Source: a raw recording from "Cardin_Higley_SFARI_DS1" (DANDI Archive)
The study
MeCP2 regulates gene expression; its loss causes Rett syndrome and its excess causes MECP2 duplication syndrome. The authors image the neocortex of awake, head-fixed control, MeCP2 knock-down and MeCP2 overexpression mice to compare large-scale activity.

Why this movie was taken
It is one excerpt of many recordings, not chosen for its content; it may be uneventful. Male mouse 403, CRISPR MeCP2 overexpression; no stimulus listed. Dorsal neocortex, both hemispheres from above, possibly rotated or mirrored. GCaMP brightens with pooled neural activity; each pixel pools many cells. The authors corrected for blood flow, but changes along the midline and rear veins are likely residual blood signal; mottling is noise. Left: fluorescence, fixed contrast. Right: dF/F against each pixel's clip mean, smoothed, -3.3% (black) to +4.2% (white). 200 frames, 0 to 59.7 s, each averaging 3 raw frames (10 Hz), about 0.3 s apart. Every 4th line used, then interpolated; no motion or bleaching correction added. Scale not recorded. Wheel speed (2 s means): zero at 0-6 s; running at 6-10 and 12-14 s, then throughout 16-48 s; near zero at 48-58 s; running at 58-60 s. Face movement was highest at 30-34 s.

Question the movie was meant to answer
Does cortical fluorescence change during this minute, where, and does any change relate to running or face movement?

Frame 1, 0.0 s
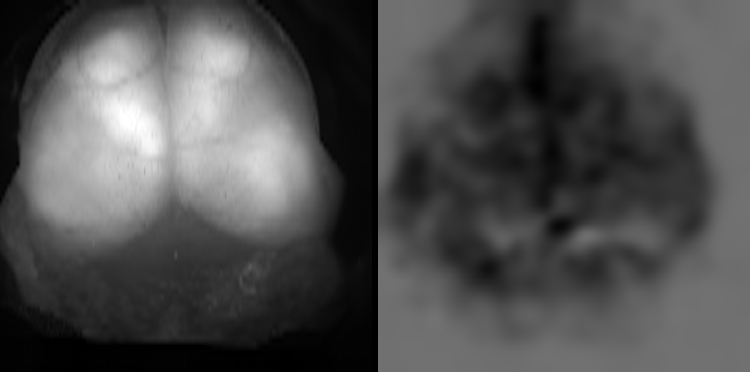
The dorsal neocortex of an awake mouse is in a comparatively quiet state, with the wheel still. GCaMP fluorescence across most of both hemispheres lies below its average for the minute, with no single area standing out as active. That average includes long bouts of running, so "low" is relative and does not mean silent. Bleaching alone would tend to make the first frame high, so it does not readily explain this.

The two hemispheres meet at the midline, with the dimmer tissue behind them probably overlying midbrain and cerebellum. When neurons fire, calcium enters and GCaMP brightens; each pixel pools many cell bodies and processes. The raw brightness pattern also depends on indicator expression and tissue optics, so the brighter medial and frontal patches need not be more active. The very dark midline and the dark and light bands at the rear margin follow the large venous sinuses, and probably carry residual blood signal.

In other mice, locomotion and facial movement accompany arousal, when neuromodulators such as acetylcholine and noradrenaline raise activity over much of the cortex. MeCP2 overexpression could alter this coupling by changing gene expression, but one animal without a control cannot show that. The test here is whether cortical activity rises as running begins.

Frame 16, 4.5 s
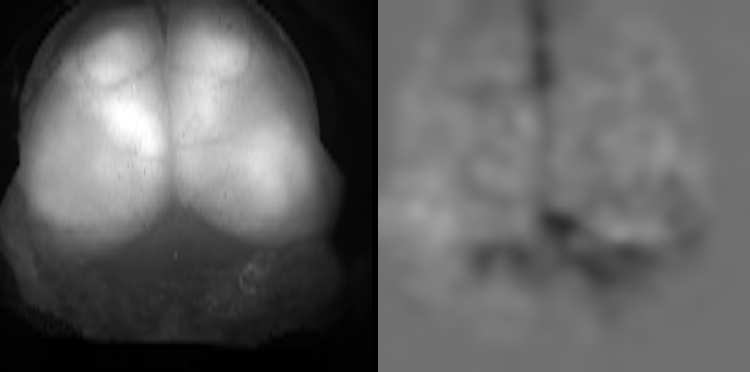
Activity across the dorsal cortex rises while the mouse is still standing. Both hemispheres stay below their one-minute average at first, recover only partly by 2.7 s, and sink to their lowest point so far, about 1.9% below average, at 3.9 s. Within 0.6 s they then reach or slightly exceed average. Frontal and posterior areas rise almost together, with frontal cortex ahead by no more than about one frame, which fits a shared brain-wide drive better than one sensory or motor area switching on.

The wheel does not turn until after 6 s, so running cannot have caused this rise. In other mice, cholinergic and noradrenergic axons across the dorsal cortex become more active before walking begins, along with whisker movement (PMC10238096). That could be happening here, but a spontaneous fluctuation or small movements off the wheel would look similar, and one bright frame cannot show that the rise lasts.

The rear veins darken at 1.2 s without a fall in cortex, which supports a residual blood signal there. At 2.7, 3.9 and 4.5 s, however, veins and cortex move the same way, so incomplete blood correction could contribute to the broad rise.

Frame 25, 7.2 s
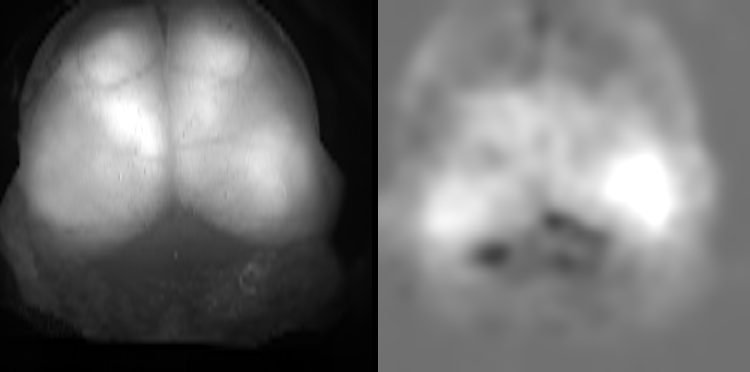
The posterior cortex switches on strongly in both hemispheres around the time the mouse starts running. Activity fell to about 1.2% below average at 6.0 s, began recovering by 6.3 s, was above average in posterior areas by 6.6 s, and forms two strong posterolateral foci by 6.9-7.2 s. The foci reach about 3% and 4% above average, with weaker activation of about 2% in central and medial cortex between them. Frontal and anterolateral cortex rises only to about 0.5-1% above average, so this is not a uniform rise.

The foci probably lie over visual areas, with retrosplenial and perhaps limb somatosensory cortex in the medial zone. In other mice, locomotion boosts visual cortex through arousal-linked neuromodulation and motor-related input. The wheel's 2 s averages cannot show whether cortex or movement leads. One focus is stronger, perhaps from unequal visual input or optics. The tissue stays in register, so sideways movement artefact is unlikely, and a paired regional rise within about a second fits neural calcium.

The earlier rise peaked at 4.8 s and was gone by 5.4 s, so it was a passing fluctuation rather than a sustained build-up to running.

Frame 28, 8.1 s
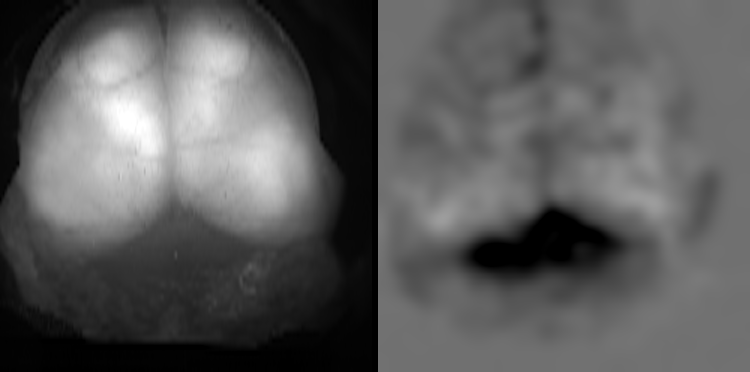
The posterior activation proves to be a brief burst. Both posterolateral foci are still active at 7.5 s, weaken sharply by 7.8 s, and by 8.1 s leave only a faint elevation at the rear edge of the cortex; the weaker medial activation fades too. GCaMP falls as firing drops and neurons pump calcium out, so a loss within about a second fits a short volley of probably visual-area activity.

The wheel averages show running from 6 to 10 s, so the burst does not simply track running. It could mark running onset, a movement or a visual event, and 2 s averages cannot separate these. Frontal cortex stays near or below average, so no sustained, cortex-wide arousal response is visible yet.

The rear venous sinuses darken at 7.5 s, largely recover at 7.8 s, then darken far more at 8.1 s, with the frontal midline also dark. Such swings, confined largely to vessels, probably reflect blood volume or slight brain movement rather than neuronal silencing.

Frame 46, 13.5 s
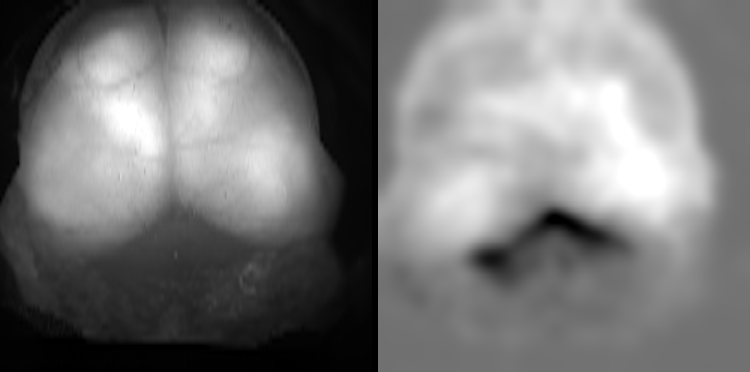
Activity now rises across nearly the whole dorsal cortex around the mouse's second running bout. The first bout had already brought a second surge: at 8.7-9.0 s cortex averaged about 1.6% above its mean, strongest posteriorly but including frontal areas more than at 7.2 s. Most cortex then fell below average from 9.9 s, spanning the pause in running, and was lowest at 12.0 s, about 1.6% below. By 12.6 s anterior and central cortex had recovered while posterior cortex stayed low, more so in one hemisphere; by 13.5 s both hemispheres average 2.7% above the mean, the largest rise so far.

The strongest activation lies posterolaterally in one hemisphere, probably over visual or neighbouring association cortex, and extends forward into likely limb somatosensory and motor areas. Such breadth fits arousal-linked neuromodulation combined with movement and sensory signals, better than visual input alone. The rear sinus and midline were black with the cortex at 12.0-12.3 s, so blood may have deepened that low, but the sinus darkens again as cortex brightens at 13.5 s and so does not simply drive the rise.

Two running bouts now coincide with posterior activation, which strengthens the link with running, but the 2 s averages cannot show which comes first.

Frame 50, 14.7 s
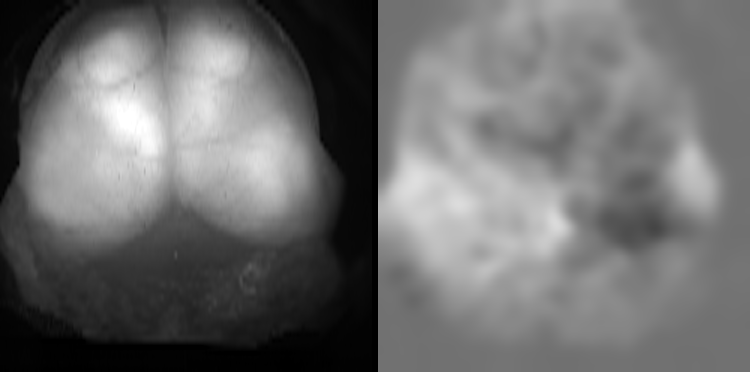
The broad activation drains away over about 1.2 s, and the balance between the hemispheres reverses. Frontal and medial cortex drop first, leaving posterolateral activity at 13.8 s, strongest in the hemisphere that led at 13.5 s. By 14.1 s both posterior regions are about equal, and by 14.4 s the opposite one leads, 3.4% against 1.3% above average. By 14.7 s the formerly leading visual region is near average, and below it medially, while the other hemisphere still stands about 2.5% above; average cortical activity remains about 1% high.

This decline spans the end of the 12-14 s running bout, so less locomotor drive could explain it, with calcium clearing as firing drops. Face movement, however, climbs to its second-highest level of the minute in the 14-16 s average, so the animal is not quiet, and facial or postural movement could sustain activity after the wheel stops.

The reversal could reflect unequal visual or body-related input, but residual blood signal probably contributes: brightness reaches the extreme lateral edges and the tissue behind cortex at 14.1 s, and the rear sinus flips from dark to bright within that frame, then to dark mainly on one side at 14.4 s. The cortex stays in register, so a sideways shift is a poor explanation.

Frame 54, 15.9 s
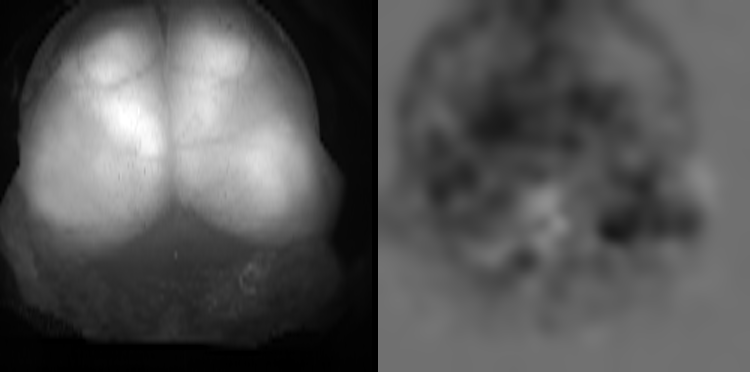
The cortex settles into a broad low once the wheel stops. Activity crosses its one-minute average at 15.3 s and lies about 1.2% below it over both hemispheres by 15.9 s, lowest in paired central patches, probably motor or limb somatosensory cortex, and along the posterior margin of the hemisphere that had led at 13.5 s. The opposite posterior cortex, still 1.6% above average at 15.0 s, reaches average by 15.3 s and drops below it by 15.6 s, so the hemispheric imbalance has largely closed.

The wheel averages show no running from 14 to 16 s, and a similar low spanned the previous pause. Loss of locomotor drive could explain both, with calcium cleared as firing falls. The low is not simply a quiet animal, though: face movement averages higher in these two seconds than in any earlier bin, so facial movement alone does not keep cortex active. This is reduced pooled activity, not silence.

The brightest signal, at 15.0 s, sits where the midline meets the rear veins and trails along the cortical margin. That vessel-like shape suggests residual blood signal, strengthening the earlier doubt about the hemispheric reversal. Faint posteromedial brightness remaining at 15.9 s could be retrosplenial activity, but its closeness to the sinus leaves this uncertain.

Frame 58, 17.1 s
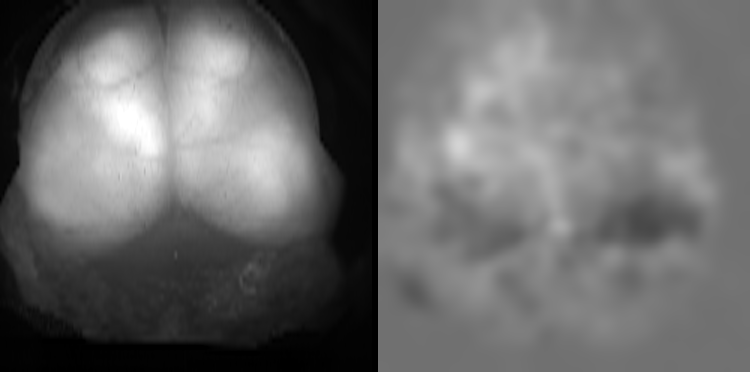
The cortex switches on abruptly at about the start of the long running bout. Most of it stays low through 16.5 s, about 1.4% below average, with paired central patches deepest at 16.2-16.5 s. It partly recovers by 16.8 s and jumps by 1.7% within 0.3 s, reaching about 0.9% above average at 17.1 s. Frontal and central cortex of one hemisphere leads, at about 1.5%, with a lateral focus there, probably over limb or whisker somatosensory cortex.

This pattern fits motor commands, body sensation and rising arousal drive as running resumes. The wheel averages show running from 16 s, so the rise may follow movement onset, but 2 s bins cannot prove that order. Posterior cortex lags: probable visual areas are only at or slightly above average, and a strip along the posterior margin stays below it, more deeply in one hemisphere. This onset therefore does not repeat the posterior lead seen at 7.2 s.

The posteromedial brightness at 15.9 s becomes a band along the rear sinus at 16.2 s, so residual blood now seems likelier than retrosplenial activity. The frontal midline also jumps at 17.1 s, so blood may add to the broad rise.

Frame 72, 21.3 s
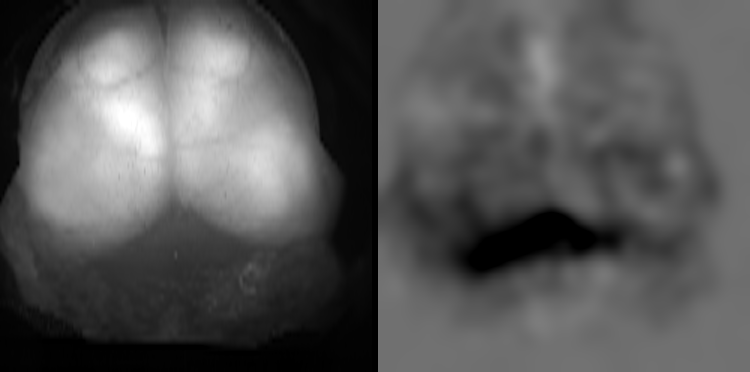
The cortex surges twice during continuous running, falling back each time. By 17.7 s the activation that began in frontal and lateral cortex has spread across both hemispheres, averaging 1.7% above the mean and strongest in one hemisphere's frontal and probable somatosensory cortex. Posterior cortex largely joins within 0.6 s, so its earlier low was a lag rather than a failure to respond. Activity returns to about average by 18.6 s, rises broadly to 1.5% at 19.2 s, is half that by 19.8 s, reaches average at 20.7 s and lies about 0.7% below it at 21.3 s. That low is about half as deep as the lows in the pauses.

The mouse runs throughout, so locomotion alone does not set each surge; fluctuating arousal, stride or facial movement could drive them.

The rear sinus darkens at 18.6 s and stays dark from 19.2 s, deepening by 20.7-21.3 s. Since it is dark through the high phase of the second surge as well as the later low, it does not simply mirror the cortex, although it may deepen the neighbouring posterior low. The frontal midline stays above average the whole time and brightens with both surges, so residual blood signal may inflate them.

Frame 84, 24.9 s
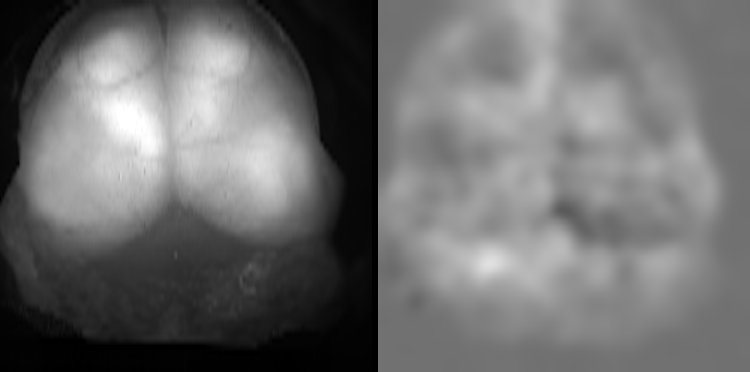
The cortex keeps fluctuating around its one-minute average during continuous running, with smaller rises than at the start of the bout. Both hemispheres recover from the low by 21.6-21.9 s and stay modestly active at 22.5 s, about 0.7% above average. Activity then sinks to near or slightly below average from 23.1 to 24.3 s, before rising broadly again to about 1% by 24.9 s. That last rise favours paired central patches, probably motor or limb somatosensory cortex, while the most frontal cortex and one hemisphere's posteromedial strip lag. Stride-related input or shifting arousal could produce this, but one frame cannot show that it lasts.

The rear sinus stays dark through 23.4 s, nearly clears at 23.7 s, darkens again at 24.0-24.6 s and gives way to a bright spot along one arm at 24.9 s. The cortex stays in register through these reversals, so sideways brain movement is too small to produce them; pulsatile or respiratory changes in venous blood, or slight movement in depth, are likelier. Blood may therefore inflate the final rise. The frontal midline, by contrast, stays bright throughout, perhaps because running shifts venous blood for longer.

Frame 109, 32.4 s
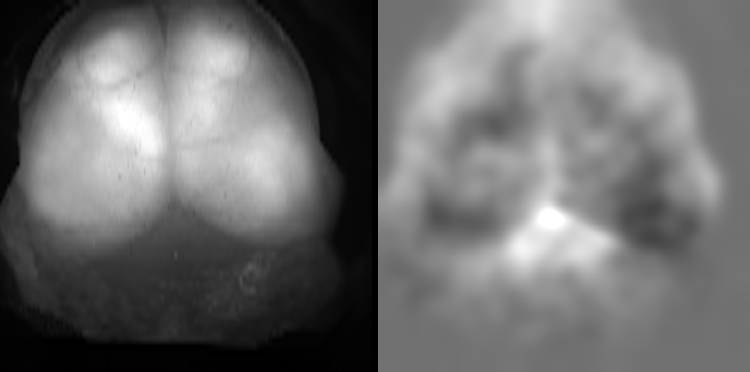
The cortex produces one of its strongest surges as face movement climbs to its highest level, then splits by region while running continues. Before that it swings modestly: low at 25.8-26.1 s, about 1.2% above average at 27.0-27.3 s, raised in only one hemisphere at 28.2 s, near average at 28.8 s with posterior cortex lowest, and high again at 29.7 s. At 31.5-31.8 s nearly all dorsal cortex averages 2.1-2.2% above the mean, second only to 13.5 s, with frontal and central areas of both hemispheres taking part. By 32.4 s central and posterior activity has drained away, leaving frontal and anterolateral cortex about 1.6-2% high while probable visual areas are at or below average.

Arousal together with whisker, mouth and orofacial motor signals could drive the surge and the anterolateral remnant, as it comes mid-run without faster running in the wheel averages. However, the remnant merges with a bright rim and frontal midline, and the rear sinus, dark for much of the earlier run, is bright from 29.1 s and intensely so at 30.9-32.4 s. Altered venous blood volume during facial movement probably contributes, so the purely neural size of the response is uncertain.

The frontal midline weakens at times but stays above average throughout, so a lasting running-related shift of blood signal remains possible.

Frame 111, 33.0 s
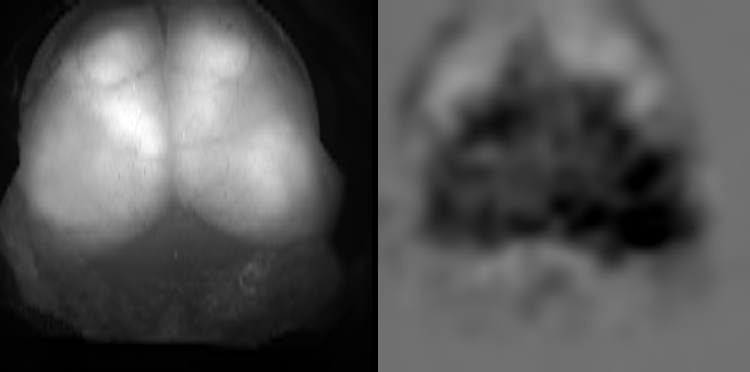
Activity drops steeply across central and posterior cortex in both hemispheres while the mouse is still running and face movement is at its highest. Probable visual areas, already low, deepen first at 32.7 s, more in one hemisphere. By 33.0 s the low includes medial, probable limb somatosensory and posterior motor cortex. A synchronized lull in firing, with calcium being cleared, could produce this, so strong movement does not guarantee high pooled activity.

Anterolateral cortex stays modestly above average on both sides. These patches now stand apart from the rim and frontal midline, which have both dimmed, so a contribution from orofacial motor or whisker and mouth sensory activity looks somewhat more plausible than at 32.4 s.

The rear sinus loses its intense brightness over the same 0.6 s. This shared decline suggests that rising blood volume, which absorbs light, or brain movement may exaggerate the cortical fall. The tissue behind cortex stays near average, which argues against a uniform loss of light.

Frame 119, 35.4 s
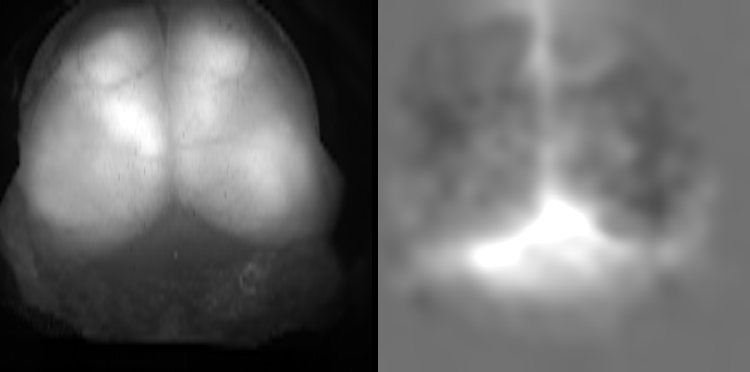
The cortex recovers from its deep lull but does not become active: it stays at or below its one-minute average as running continues, now at one of the bout's slower speeds. Anterior areas rebound by 33.3 s, while probable visual cortex in one hemisphere stays deeply low and eases only to about 0.9% below average at 33.9 s. Activity then sags again to about 1.2% below average at 34.8-35.1 s, most in that hemisphere's lateral and posterior cortex, and regains average at 35.4 s. Weaker or less synchronized firing could explain this, and it again shows that running alone does not sustain high pooled activity.

The frontal and anterolateral elevation is gone by 33.6 s, apart from a faint frontal remnant, and these areas are below average by 34.8 s. It ends while the 2 s average still shows high face movement, so whisker, mouth or orofacial input may have driven its onset but did not hold it up for the whole period.

The rear sinus flares within 0.3 s at 35.4 s, with the midline, as cortex regains average, so venous blood may exaggerate that recovery. It had also brightened at 34.5 s while cortex sank, so the shared decline noted at 33.0 s is not a consistent coupling.

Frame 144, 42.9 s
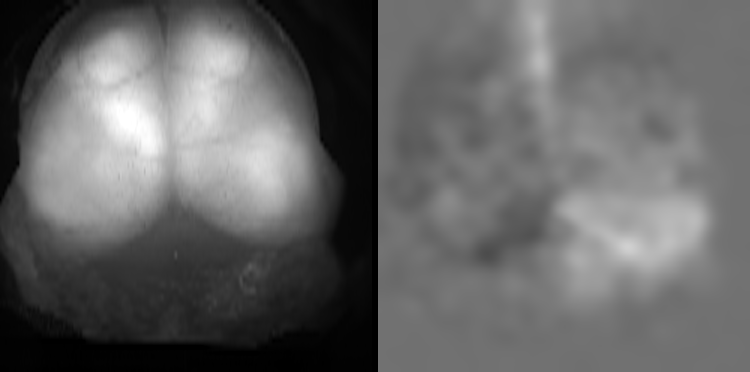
The cortex surges twice more during continuous running, then settles near its one-minute average. After one more dip at 36.0 s, both hemispheres rise to about 1.7% above average at 36.9 s, strongest posteriorly, and again to 1.6% at 38.7 s, when one hemisphere's posterior cortex lags far behind. That region then sinks to about 1.3% below average at 39.6-39.9 s. Activity is near average at 40.5 s and rises moderately, to about 1.1%, at 41.7 s. Neither surge comes with a new running onset, so arousal, facial or stride-related input within the run could drive them.

The rear sinus is intensely bright at 36.9 and 38.7 s, so residual blood probably inflates their posterior part, but frontal, central and lateral cortex also takes part.

By 42.9 s posterior cortex in the hemisphere that had lagged, probably including visual areas, is about 1.2% above average, while the opposite hemisphere is about average or slightly below, lowest posteromedially. Unequal visual input or one-sided body signals could cause such a split. The elevation is brightest along one arm of the rear sinus and reaches the tissue behind cortex, so uneven venous blood fits at least as well; the cortex stays in register, which argues against a sideways brain shift. The sinus also brightens with the cortex at 41.7 s and fades with it at 40.5 s, so these broad swings may not be wholly neural.

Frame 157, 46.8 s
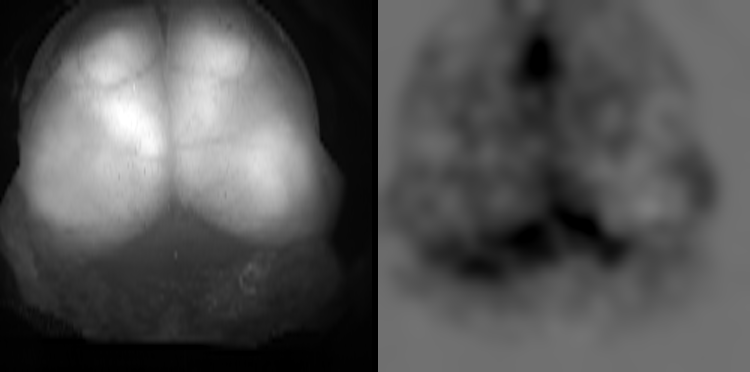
The cortex stays mostly near or modestly above its one-minute average for this stretch of running, dips slightly at 44.7 s, then falls broadly in the last 0.6 s. At 45.6-45.9 s a pair of patches, probably motor cortex, rises in both hemispheres while posterior cortex is comparatively low. Their symmetry and distance from the large veins make a brief bilateral motor or arousal-related volley plausible. By 46.2 s they merge into a widespread elevation of about 1.2%, and by 46.8 s cortex averages 1% below the mean, except for part of one hemisphere's posterior cortex.

The wheel averages still show fast running until 48 s, so this low is not clearly a response to stopping, although slowing within the last 2 s bin is possible. The frontal midline and rear sinus darken sharply with it, so blood may exaggerate the fall.

The one-sided posterior elevation of 42.9 s is gone by 43.2 s, the sinus brightens on both sides at 43.5 s, and it then keeps reversing within about a second. This favours venous signal over lateralized visual activity.

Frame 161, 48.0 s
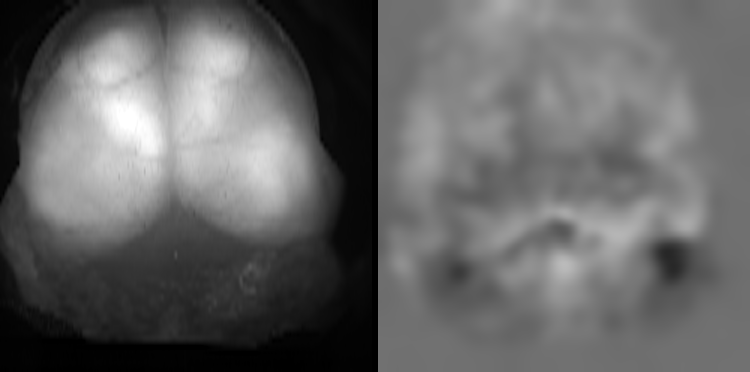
The broad low of 46.8 s was only a brief dip: cortex returns to about its one-minute average within 0.3 s, and anterior and lateral cortex in both hemispheres are modestly above it by 48.0 s. Because this recovery comes while the wheel averages still show running, the dip now looks unlikely to have been the start of a quiet state after slowing. Renewed motor, body-sensory or arousal drive could lift the anterior areas as the bout ends, but the rise is weak. A band across posterior-central cortex, probably including medial visual and association areas, dips at 47.7 s and only returns to about average, so the recovery is uneven.

Part of the dip may not have been neural, since the frontal midline recovered with it and turned bright by 47.4 s. The rear sinus nearly clears, darkens strongly at 47.4-47.7 s, then gains a bright border at 48.0 s. Paired dark and bright edges there suggest slight brain movement, perhaps as the mouse's posture changes, so the bright posterior margin is weak evidence of visual activity.

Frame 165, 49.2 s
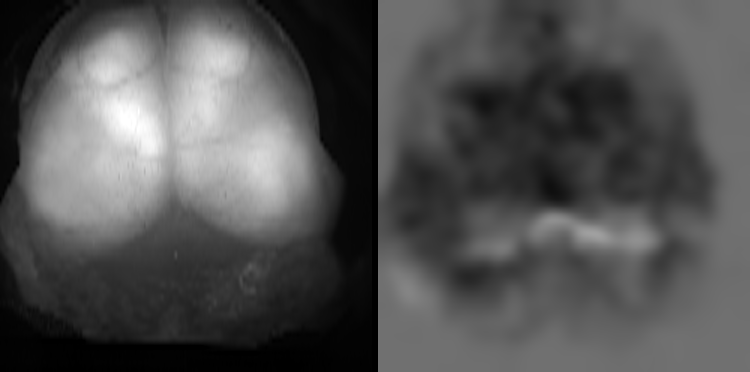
The cortex falls into one of its deeper lows of the minute just as running ends. Activity is still about 0.6% above average at 48.3 s. Paired central areas, probably motor and limb somatosensory cortex, sink first at 48.6 s. By 49.2 s cortex averages 1.6% below the mean, deepest in central and posteromedial areas at more than 2%. Probable visual areas sink almost as far, and only a strip along the rear sinus stays near or above average.

The wheel averages are near zero from 48 s, so losing motor, body-sensory and arousal drive could explain this stepwise, bilateral fall, with calcium clearing as firing drops. In other mice, cholinergic and noradrenergic axons over the dorsal cortex quieten slowly as walking ends (PMC10238096). The fall resembles the lows in earlier pauses, which strengthens a link with stopping. Similar dips during running, as at 46.8 s, mean stopping is not the only possible cause.

The rear sinus flares at 48.3 s and fades to a thin bright line, so cortex and sinus end in opposite states. Venous blood changing at the halt could explain the flare and the bright strip bordering it. The frontal midline darkens with cortex, so residual blood signal may deepen the low.

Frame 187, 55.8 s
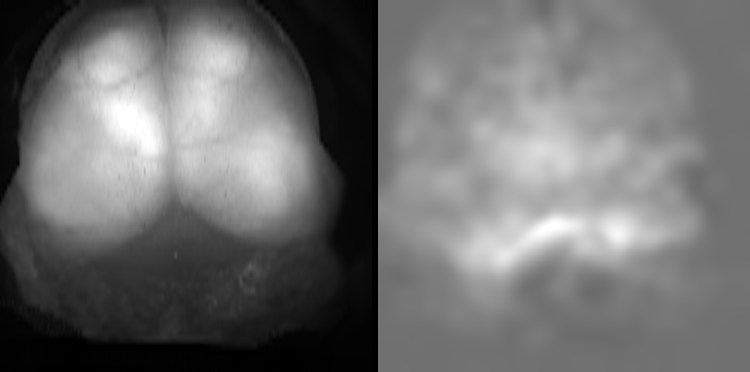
The cortex stays subdued for several seconds after running stops, then becomes broadly active while the wheel is still nearly motionless. Both hemispheres partly recover from the stopping-related low by 50.4 s, sink again to about 1-1.5% below average through 51.3-53.7 s, mostly in central areas, and remain about 0.9% low at 54.6 s. This prolonged quiet, the longest of the clip, fits weaker motor, body-sensory and arousal drive at rest.

From 55.2 s cortex climbs 2% in 0.6 s, and by 55.8 s nearly all of it is above average, most strongly in medial central cortex, probably including retrosplenial and limb somatosensory areas. Running cannot explain this rise. Face movement is somewhat higher in the 54-56 s average than just before, so a facial or body movement off the wheel, with its arousal, is a reasonable candidate; a spontaneous fluctuation remains possible. The earlier resting rise at 4.8 s was similarly broad but faded before running.

The rear sinus and midline, intensely dark at 54.6 s, reverse as cortex brightens, so a blood contribution is likely, especially medially. The rise also reaches frontal and lateral cortex far from these veins, making some neural component plausible, but one frame cannot show that it lasts.

